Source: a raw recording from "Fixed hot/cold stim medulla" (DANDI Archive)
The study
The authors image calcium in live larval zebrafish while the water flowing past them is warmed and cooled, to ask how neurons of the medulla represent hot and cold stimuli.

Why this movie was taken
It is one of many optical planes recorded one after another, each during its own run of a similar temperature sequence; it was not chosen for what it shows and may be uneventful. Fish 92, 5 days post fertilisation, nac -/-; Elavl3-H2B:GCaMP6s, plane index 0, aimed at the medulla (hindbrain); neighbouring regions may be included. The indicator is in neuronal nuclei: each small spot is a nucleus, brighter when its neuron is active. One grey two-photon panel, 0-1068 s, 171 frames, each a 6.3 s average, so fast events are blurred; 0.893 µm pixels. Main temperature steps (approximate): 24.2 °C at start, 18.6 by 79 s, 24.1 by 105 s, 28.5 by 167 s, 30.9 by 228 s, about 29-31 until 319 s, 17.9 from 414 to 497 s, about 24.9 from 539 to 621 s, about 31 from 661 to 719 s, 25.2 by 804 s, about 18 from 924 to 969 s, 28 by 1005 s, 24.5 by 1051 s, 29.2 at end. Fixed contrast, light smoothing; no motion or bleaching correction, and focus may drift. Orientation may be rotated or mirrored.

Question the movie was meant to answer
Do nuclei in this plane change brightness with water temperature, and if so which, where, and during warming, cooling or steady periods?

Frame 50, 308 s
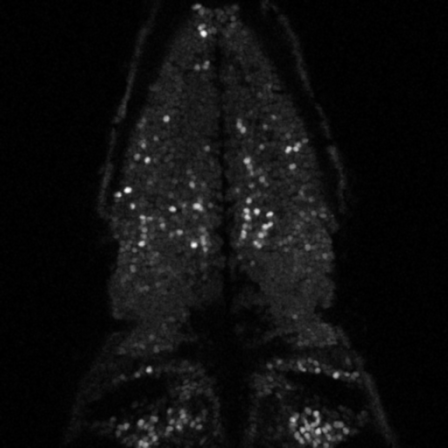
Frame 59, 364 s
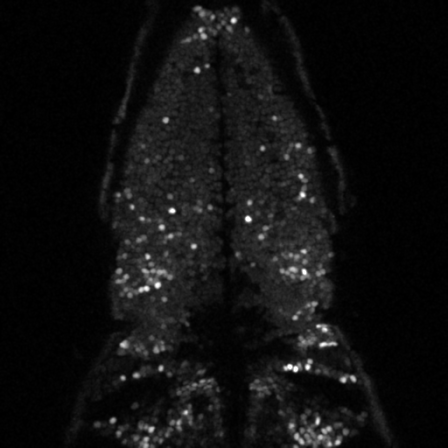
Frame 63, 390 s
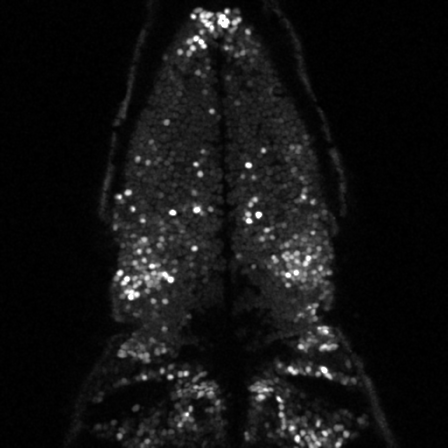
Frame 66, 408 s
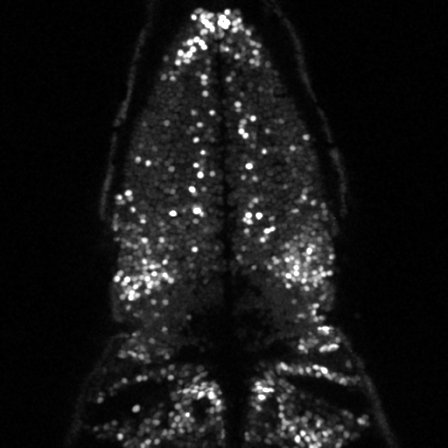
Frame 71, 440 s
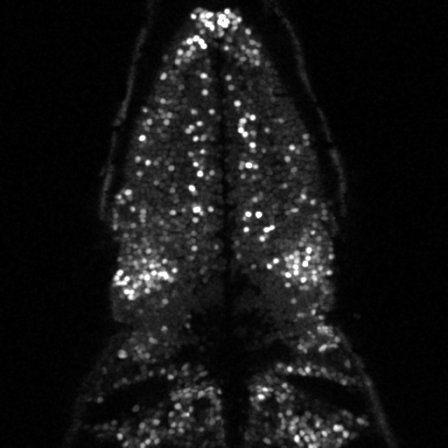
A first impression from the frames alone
One paramedian network appears to burst in heat but fire steadily in deep cold. Seen: strings beside the midline flare for one or two frames in heat, yet once recruited in cooling (396-408 and 898-905 s) they stay bright through the 18 °C holds. The notes report that about half of the measured heat-bursting positions were also active in cold. In cold the onset is abrupt: few column cells at 390 or 880 s, many at 408 or 905 s. Inference: a shared premotor or arousal ensemble may switch between episodic and tonic modes at opposite thermal extremes. Slow nuclear calcium could merge frequent short bursts in cold into apparent steady firing.

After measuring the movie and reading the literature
Same hindbrain cells pulse in heat, glow in cold
In one larval zebrafish plane, 38 of the 46 nuclei beside the hindbrain midline that flashed together briefly in warm water also stayed bright in cold water, but the movie cannot show whether the cold glow is steady firing, fast bursting or a general cold-driven calcium rise.

Neurons of the medulla can report temperature, drive swimming, or both. The first reader saw strings of nuclei beside the midline that flashed in warm water and glowed through cold, and proposed one network switching mode. The tests that would prove such a switch, tail tracking, full-rate traces and voltage, cannot be run on this movie.

What can be counted holds. The paramedian band shows 12-14 brief population events in heat, 12-44 s apart. Of 46 nuclei that join them, 38 are also active in the 18 °C holds, against 26 of 50 others (p = 0.002). Independently made heat and cold maps share 43-53% of peaks, against 6-10% by chance. Between heat events these nuclei fall almost to baseline; in cold they stay about five times the height of a heat event, with small relative fluctuation, clipped or not. The cold level declines through the long hold, and similar synchronous events also occur near 24-26 °C during temperature change.

The next plane of the same fish agrees: 36 of 39. Fish 73 agrees only in part: 37 of its 63 burst cells were not cold-active (p = 0.08). Three other movies had too few clear heat events. The overlap is thus firm in one fish.

Several measurements go against a richer story. Heat events meet or follow motion blur in this plane (p = 0.017), but not by the first measure tried nor in plane 1. Cells seem less synchronous in the long cold hold (pair correlation 0.05 against 0.50), yet the short hold, plane 1 and the second hold of fish 73 keep 0.2-0.5, and left and right sides still covary at 0.75. Recruitment is staggered in the slow cooling but near-synchronous in the first, at a blurred frame. I do not claim desynchrony.

Each frame averages 6.3 s, which could make fast bursts look steady. Simulated bursts at the heat rate are too rippled and too low to explain the plateau, but bursts every few seconds would come close. Cold calcium is also not special to these cells: 115 of 204 lateral nuclei show it.

Cooling to 11 °C is already known to cause a reversible hindbrain calcium surge (PMC8996001). The cold half here is probably a milder case. What is left as new is the overlap with heat-burst cells. The simplest account is two causes on shared cells; cause and mechanism are untested, and a switching premotor or arousal ensemble remains inference.

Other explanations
1. Same bursts at a higher rate in cold, merged by indicator and frame averaging (about 20%). Not excluded. Simulated bursts at the heat interval of 19-25 s with 9 s decay give ripple 0.54-0.59 and plateau 0.6-0.8 of one burst; 20 s decay gives about 0.3 and 1.0-1.3; observed are about 0.15 and 5. So the heat rate plus slow decay fails, but bursts every 3-6 s come close or fit. Some shared nuclei halve in one 17.9 °C frame, which suggests decay of about 9 s or less, though noise may contribute.

2. One premotor or arousal network switching from episodic to tonic mode (the first reader's view, about 15%). Shared cells and remaining left-right covariation are for it; widespread cold activity outside burst cells, no tail record and no cell identity leave it untested.

3. Artefact or different cells (about 10% together). Focus or motion: synchrony is 0.57 without blurred frames, but single-plane data may mix depths as temperature shifts the brain. Clipping: 25 of 96 nuclei had clipped pixels in the holds; unclipped ones give the same result. Different neighbours: the coincidence test argues against this for most peaks, but half of the map peaks do not coincide.

A general or harmful cold calcium rise is one form of the best explanation: background in the low-activity mask rose 22-24% in cold.

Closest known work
Nearest: PMC8996001 (opened), nuclear GCaMP6s larvae cooled to 11 °C. Same: hindbrain calcium rises within about 30 s, with variable onset across neurons, stays high in cold, falls within 2 min of rewarming. It also reports decorrelated premotor activity. Differs: colder, read as an anaesthetic calcium surge, no heating arm. So the cold half is known; what is left as new is that nuclei bursting together in heat are also, mostly, the ones sustained in cold, at 18 °C.

PMC12151342 (passages opened): larval zebrafish neurons combining temperature and swimming signals. Differs: 25-28 °C behaviour, modelled activity, no deep cold.

PMC7618495 (passages opened): modular reticulospinal activity in swimming; a lead for identity only.

PMC10611468 (passages opened): thermosensory thalamus review; no closer case in the passages read.

PMC6134141 (listed in a check, not opened): hindbrain activity during swimming.

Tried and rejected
Whole-medulla sharpness showed no excess blur at event frames (p = 0.31), only one frame earlier (p = 0.03); a background mask was then used. That choice came after the first result, so the movement link is weak. The mask removes slow change and cannot exclude continuous movement in cold. Absolute skin-edge sharpness, hold against 25 °C: main 0.252 against 0.228, plane 1 0.226 against 0.220, fish 73 slightly lower at 0.244 against 0.248.

Nuclei were chosen by their brightest frames, which favours cold-active cells; overlap was therefore repeated with separate maps. The two planes of fish 92 were not matched cell by cell, so some nuclei may be counted twice. Lateral nuclei gave 1 heat-burst cell, not cold-active, so overlap there is untested. A check gave no pair correlation for the short hold; a check is used. Whether fluctuations in cold exceed noise was not measured, so low pair correlation may be partly noise. The first registration script failed and was rewritten.

Averaging: each frame is a 6.3 s mean of 15 raw frames, so the 'steady' appearance of bursts closer than about 6 s could come from averaging; the spatial overlap and the lack of heat-rate ripple could not. Fixed contrast clips bright nuclei, which was checked.

